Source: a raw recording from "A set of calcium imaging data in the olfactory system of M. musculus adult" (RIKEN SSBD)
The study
In vivo two-photon GCaMP imaging of sensory neuron cell bodies, their axon terminals in glomeruli, and mitral/tufted cells, comparing activity during nasal airflow (natural breathing, artificial sniffing or continuous flow) and during odors at several dilutions.

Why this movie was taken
It is one trial of many, not selected for what it shows. A living, tracheotomized adult mouse expresses the calcium sensor GCaMP3 (brighter when calcium rises) in mitral/tufted cells; the structures are inferred to be their dendrites in glomeruli. Odor: valeraldehyde 1:100 (inferred from the file label), for 12 s; onset about 55 s is inferred, not recorded. Artificial sniffing, one cycle per 0.6 s (inferred). Both panels show the same 342 x 24 µm strip, 0.66 µm per pixel. Top: fluorescence, fixed contrast, lightly smoothed. Bottom: dF/F against the 48-53 s mean, 4 µm blur, detector offset not subtracted: black no change, red +30%, yellow +80%, white +150% or more, blue -25%, cyan -50%. 281 frames, 0.100 s apart, each the mean of 3 scans, cover 48.0-75.9 s of an 81 s recording. No motion or bleaching correction, so tissue shifts can mimic signal changes.

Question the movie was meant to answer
Does calcium signal in this strip change around the odor period or with the sniff cycle, and if so where and when?

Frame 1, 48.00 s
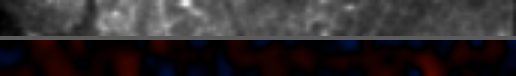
Mitral and tufted cells, the output neurons of the olfactory bulb, are at rest here before the inferred odor onset, with GCaMP3 reporting calcium in what are probably their dendritic tufts. Each tuft normally branches inside one glomerulus, where axons of sensory neurons sharing one odorant receptor release glutamate onto it. Depolarization then admits calcium through voltage-gated channels and NMDA receptors, while periglomerular and short axon cells restrain the tuft and the sensory terminals. In this tracheotomized mouse, air is drawn through the nose independently of breathing. Each artificial sniff could therefore drive the tufts on its own, since some sensory neurons are known to respond to airflow, and valeraldehyde should add input only to glomeruli whose receptors bind it.

The resting fluorescence is uneven: a brighter, textured stretch with a few intense spots lies beside a narrow dark gap, perhaps a vessel or a border between glomeruli, and dimmer neuropil extends beyond it. These differences reflect sensor expression and dendrite density as much as resting calcium. Relative to baseline, only weak, scattered rises and falls appear, matching no obvious structure, so they are probably mostly noise. One frame cannot exclude a small sniff-locked signal, and this moment itself belongs to the baseline average.

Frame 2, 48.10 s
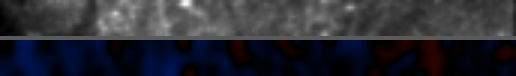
The mitral and tufted tufts may be losing a little calcium together over this tenth of a second. GCaMP3 fluorescence slips to about 4% below baseline in the dim neuropil beside the dark gap and about 3% below in the brighter textured stretch, while the neuropil farther along barely changes and keeps a few weak rises. The resting pattern of spots and gap stays essentially the same.

Averaged over a whole region the flicker is below about 1%, so detector noise is a poor explanation. The dip could be the low phase of a weak sniff-driven calcium rhythm: purified GCaMP3 releases calcium at about 5 per second at body temperature (PMC4630588), fast enough to lose part of a small signal within 0.1 s. A slight tissue movement, including a small shift in depth, fits equally well for now. Sniff coupling would require the same dip to recur about every 0.6 s. Inhibition by periglomerular cells cannot be inferred from one frame.

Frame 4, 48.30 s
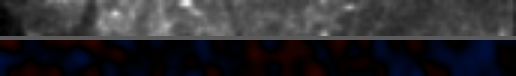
The mitral and tufted tufts beside the dark gap recover from their shallow dip. GCaMP3 in the dim neuropil stays about 4% below baseline through 48.2 s and is back at baseline by 48.3 s, and the brighter textured stretch returns with it. The neuropil farther along and the far end drift by only 1-2%, which is little more than flicker.

A dip and return confined to two neighbouring regions within 0.1-0.2 s could be part of a 0.6 s sniff cycle, in which airflow-driven glutamate release briefly lapses in some glomeruli. The spots and dark gap hold their places, so any sideways shift is small. Slight depth changes from the heartbeat, or from breathing through the tracheotomy, remain possible. A sniff-driven rhythm would need the dip to recur in the same neuropil near 48.7-48.8 s.

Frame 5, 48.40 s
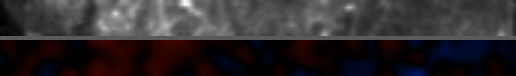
The mitral and tufted tufts in the brighter textured stretch may be showing a small, shared calcium rise. GCaMP3 there goes from near baseline to about 3% above it within 0.1 s, well short of +30%. The rise is continuous across much of that stretch, with weaker patches in the dim neuropil across the dark gap, while the far end stays at or slightly below baseline. The rise and the preceding dip involve the same two regions.

Coming 0.2-0.3 s after the shallow dip, it would suit the rising half of a 0.6 s sniff cycle: airflow-driven sensory terminals releasing glutamate onto these tufts, with other glomeruli driven less. GCaMP3 can brighten this quickly. The rise is several times the flicker of a whole-region average, but a slight depth shift would also alter signal most where bright processes are densest. Sniff-driven input would need the dip to return near 48.7-48.8 s and this rise near 49.0 s.

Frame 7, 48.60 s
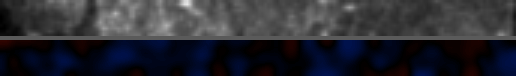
The mitral and tufted tufts beside the dark gap swing back down, as a brief sniff-driven pulse would. In the brighter textured stretch GCaMP3 weakens toward baseline at 48.5 s, while the dim neuropil across the gap reaches about +3%. By 48.6 s both have fallen 2-3% below baseline, and the neuropil farther along is slightly below as well, with only small, scattered patches still raised.

A drop of about 5% in 0.1-0.2 s does not exceed what GCaMP3 can follow if the pulse of calcium is short, so speed alone does not rule out calcium. These regions have now gone from a dip through a rise into a second fall in about half a second, close to the inferred 0.6 s sniff. If this fall bottoms at 48.7-48.8 s, a weak airflow-driven rhythm becomes more likely than noise. Pulsation of the tissue could also repeat at this rate, and one cycle cannot separate the two.

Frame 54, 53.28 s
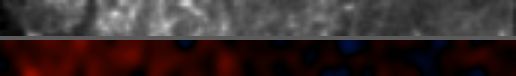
Before the inferred odor onset, the mitral and tufted tufts near the dark gap probably follow every artificial sniff weakly. GCaMP3 in the dim neuropil and the brighter textured stretch has pulsed together about every 0.6 s since 48.6 s, swinging by roughly 10% from trough to peak. The latest cycle falls to about -5% at 52.9-53.0 s and peaks at +8 to +9% at 53.2 s, eight cycles after the 48.4 s rise. A compact group of brighter processes beyond the stretch swings about half as much, and the rest of the neuropil hardly at all.

Airflow could activate sensory terminals in some glomeruli more than others, with reduced glutamate release and local inhibition between sniffs. Single pulses sometimes grow in one region only, to +15% in the dim neuropil at 50.8 s and +13% in the bright stretch at 52.0 s, which a common tissue movement would not easily produce. Sideways movement within a cycle is only about 0.1 µm. A depth pulsation remains possible.

At the far edge of the bright stretch, a small process stays above baseline through most of the cycle, but its sharper outline suggests a depth shift as readily as sustained calcium.

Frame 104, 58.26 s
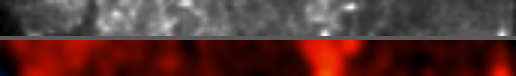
Valeraldehyde has probably reached the nose at about 55.4 s, since two groups of tufts respond at once: the dim neuropil across the dark gap and a compact cluster of processes beyond the bright stretch. GCaMP3 in both leaves baseline at 55.4 s and averages about +50% by 55.6 s. The dim neuropil peaks near +52% at 56.2 s and the cluster near +72% at 56.9 s, its brightest part near +90%. The dim neuropil fills evenly up to the gap, as one glomerulus would. The bright stretch rises less, to about +28%, and a small process at the far end brightens to about +30%. Elsewhere the tissue gains only about 5-15%, some of which may be out-of-focus light.

Both strong responders pulse with the sniff on a raised base, so calcium outlasts each burst of sensory input. They swing by 20% or more, against 5-11% before odor. At the trough of 58.26 s they remain near +18% and +32%. Confined gain with landmarks in place argues for odor-driven input rather than movement. The bright stretch peaks slightly later, by roughly 0.05 s.

The responses are already declining: by 58.0 s the cycle averages have dropped from about +61% to +42% in the cluster and from +41% to +31% in the dim neuropil.

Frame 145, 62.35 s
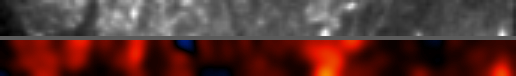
About 7 s into the inferred odor period, valeraldehyde still drives the tufts, but with a weakening base. GCaMP3 in the compact cluster averages about +35% over the current sniff cycle, down from +42% at 58.0 s. It rises from +25% at 61.95 s to +46% at 62.15 s with this sniff. The process at the far end holds at about +27%, with almost no decline. Each sniff probably renews glutamate release before calcium has cleared, so the pulses ride on a plateau.

The dim neuropil across the dark gap is still odor-driven too: it falls only to +11-13% by 61.85-61.95 s, then rises to about +29% at 62.15 s. That is seven 0.6 s cycles after the 58.0 s peak, so the phase holds. Its cycle average has dropped from about +31% to +20% while its swing has barely shrunk. The sniff-by-sniff input is therefore largely kept as the sustained part fades, as receptor adaptation or slow inhibition might produce. The bright stretch again peaks slightly later.

A small spot in that stretch now stays near +30%, while a neighbouring process stays below baseline. With fine structure altered around both and the tissue shifted by almost 1 µm, slow drift explains this pair better than new recruitment or inhibition.

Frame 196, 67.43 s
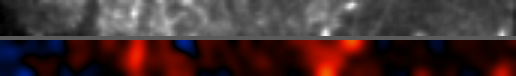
The tufts in the compact cluster still carry odor-driven calcium about 12 s after the inferred onset, while those across the dark gap are losing it. At the matching sniff phase, 67.13 s, the cluster reads close to its 62.35 s level. It averages about +32% over the last full cycle, peaking at +43% at 67.03 s and falling to +24% by 67.43 s. That cycle average is only about half of the largest early ones, so the drive has adapted slowly. A small process beside the cluster pulses clearly with the sniff, and the far-end process is slightly weaker.

The dim neuropil peaks near +26% at 66.93-67.03 s, eight cycles after the 62.15 s rise, and the bright stretch makes a broad pulse to about +25% slightly later. One cycle after 66.83 s, however, the dim neuropil lies at baseline instead of rising from +17%. The bright stretch and cluster have already turned upward at 67.43 s, so the sniff itself seems to have arrived. Thinning odor would explain this if the glomerulus across the gap needs more valeraldehyde than the cluster. Movement at the dark outer edge is less likely, because the whole of the dim neuropil is affected. The next cycles should show whether the cluster's plateau decays too.

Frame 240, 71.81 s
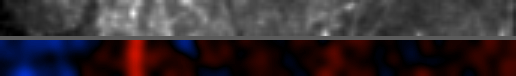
The compact cluster has lost its odor drive, as expected once valeraldehyde leaves and sensory terminals stop renewing glutamate release. GCaMP3 there makes one last weak pulse to +28% at 67.5 s, falls to about +5% by 67.9 s and reaches baseline by 68.4 s, while the far-end process fades over the same second. Bright landmarks dim but remain in place, so calcium clearance explains the loss better than movement out of focus.

The dim neuropil across the dark gap drops through baseline at 67.7 s and stays 5-16% below it on average, with its deepest parts near -25% at 71.52-71.62 s. The fall comes within a second of the odor response ending and covers the whole region up to the gap. Sideways drift is only about 1 µm, enough for a few percent at most. Reduced resting activity is therefore plausible, from adapted sensory input or lingering inhibition, though a depth shift or vascular change is not excluded. Sniff coupling persists: the bright stretch still swings by about 9%, as before odor, but the dim neuropil by only about 7% instead of 11%. The upturn at 71.8 s falls eight 0.6 s cycles after the 67.0 s peak.

The small raised spot in the bright stretch and its depressed neighbour outlast the odor, supporting drift for that pair.

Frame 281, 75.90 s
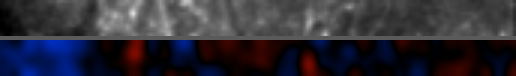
The tufts show no renewed odor response about 8 s after the inferred offset, but weak sniff coupling probably persists. GCaMP3 in the dim neuropil across the dark gap comes closest to baseline at 75.4-75.5 s, about -8% on average, sinks to -15% at 75.7-75.8 s and begins recovering by 75.90 s. The bright stretch rises to about +8% at 75.4 s, dips to -4% at 75.7-75.8 s and partly recovers. The high phase falls 14 cycles of 0.6 s after the 67.0 s peak, as continued airflow drive would predict.

At matching phase, the dim neuropil at 75.4 s resembles 71.81 s, so its lowered base has neither deepened nor clearly recovered. A fall that came with odor offset and then held steady fits reduced input or lingering inhibition better than a continuing drift, though a single shift in depth could also hold it there.

A small process in the neuropil beyond the bright stretch now stays near +10 to +20% through the cycle. Its outline is sharper and parts of the adjoining tissue read below baseline, so drift explains it better than a late calcium response.

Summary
Mitral and tufted tufts gather glutamate from sensory axons, normally one receptor type per glomerulus, and GCaMP3 reports the resulting calcium. Before odor, the dim neuropil across the dark gap and the brighter stretch pulsed together about every 0.6 s by roughly 10%, probably with airflow; the compact cluster beyond the stretch pulsed about half as much.

At about 55.4 s the dim neuropil and the cluster responded together, each averaging about +50% by 55.6 s. The dim neuropil peaked near +52% at 56.2 s and the cluster near +72% at 56.9 s, with weaker rises in the bright stretch and a far-end process. Both strong responders pulsed with the sniff, by about 20%, on a plateau that declined through the odor. Sensory terminals probably renewed glutamate with each sniff before calcium cleared.

The dim neuropil missed its next pulse at about 67.5 s, dropped through baseline at 67.7 s and stayed about 12% below it. The cluster made one last weak pulse at 67.5 s, was down to about +5% by 67.9 s and reached baseline by 68.4 s. Sniff pulses continued to the end, smaller than before odor in the dim neuropil but unchanged in the bright stretch.

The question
Yes. Calcium rises strongly in the dim neuropil and the cluster from about 55.4 to 67.2-67.6 s, matching the inferred 12 s odor, and more weakly in the bright stretch and far-end process. Landmarks held within about 1-2 µm, too little movement to explain it. Three other trials of the same field with the same odor show the same responding regions.

The signal also changes with the sniff. A rhythm of 0.6 s per cycle is clear before, during and after odor in the dim neuropil, bright stretch and cluster, well above the roughly 1% noise of regional averages, and the other trials repeat it. Odor enlarges it about fourfold in the cluster and nearly twofold in the dim neuropil. Sideways movement per cycle is about 0.1 µm. Without an airflow trace, sniffing as its cause remains an inference, and depth pulsation could add to the small baseline swings. No odorless trial was seen, so valeraldehyde itself is the probable cause, not a proven one.

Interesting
1. The plateau declines at different rates: by 64-67 s the cluster averages about half of its early peak and the dim neuropil about 40%, while the far-end process keeps about 80%. Falling odor concentration alone would have to act unequally. Receptor adaptation or presynaptic inhibition could differ between glomeruli, and adapting glutamate input onto mitral/tufted cells is common in other recordings (PMC8059884). The decline is certain, the cause unknown. Imaging terminals and tufts together, with a photoionization detector recording odor, would separate these.

2. After odor, the dim neuropil sits about 12% below its pre-odor level, with a sniff swing of about 7% instead of 11%. The same drop of 9-15% follows odor in the three other trials and moves with the tissue in one where the field was shifted, so chance drift is unlikely. In other work, suppressed calcium in these cells usually accompanied reduced glutamate input (PMC8059884), which points to adapted sensory drive. Lingering inhibition or a vascular change is possible too. My confidence is moderate. Blank-air trials, glutamate imaging and a calcium-insensitive red marker would distinguish them.

3. The bright stretch peaks about 0.05 s after the dim neuropil during odor, but shows no such lag before or after it. The other trials give 0.04-0.05 s. Odor may advance the pulses in the strong responders or delay those in the stretch, through distinct receptor inputs, inhibition or different proportions of mitral and tufted dendrites. The lag is shorter than one frame, so I am only moderately sure of its size. Faster scanning against recorded airflow, with varied sniff rate, would test it.

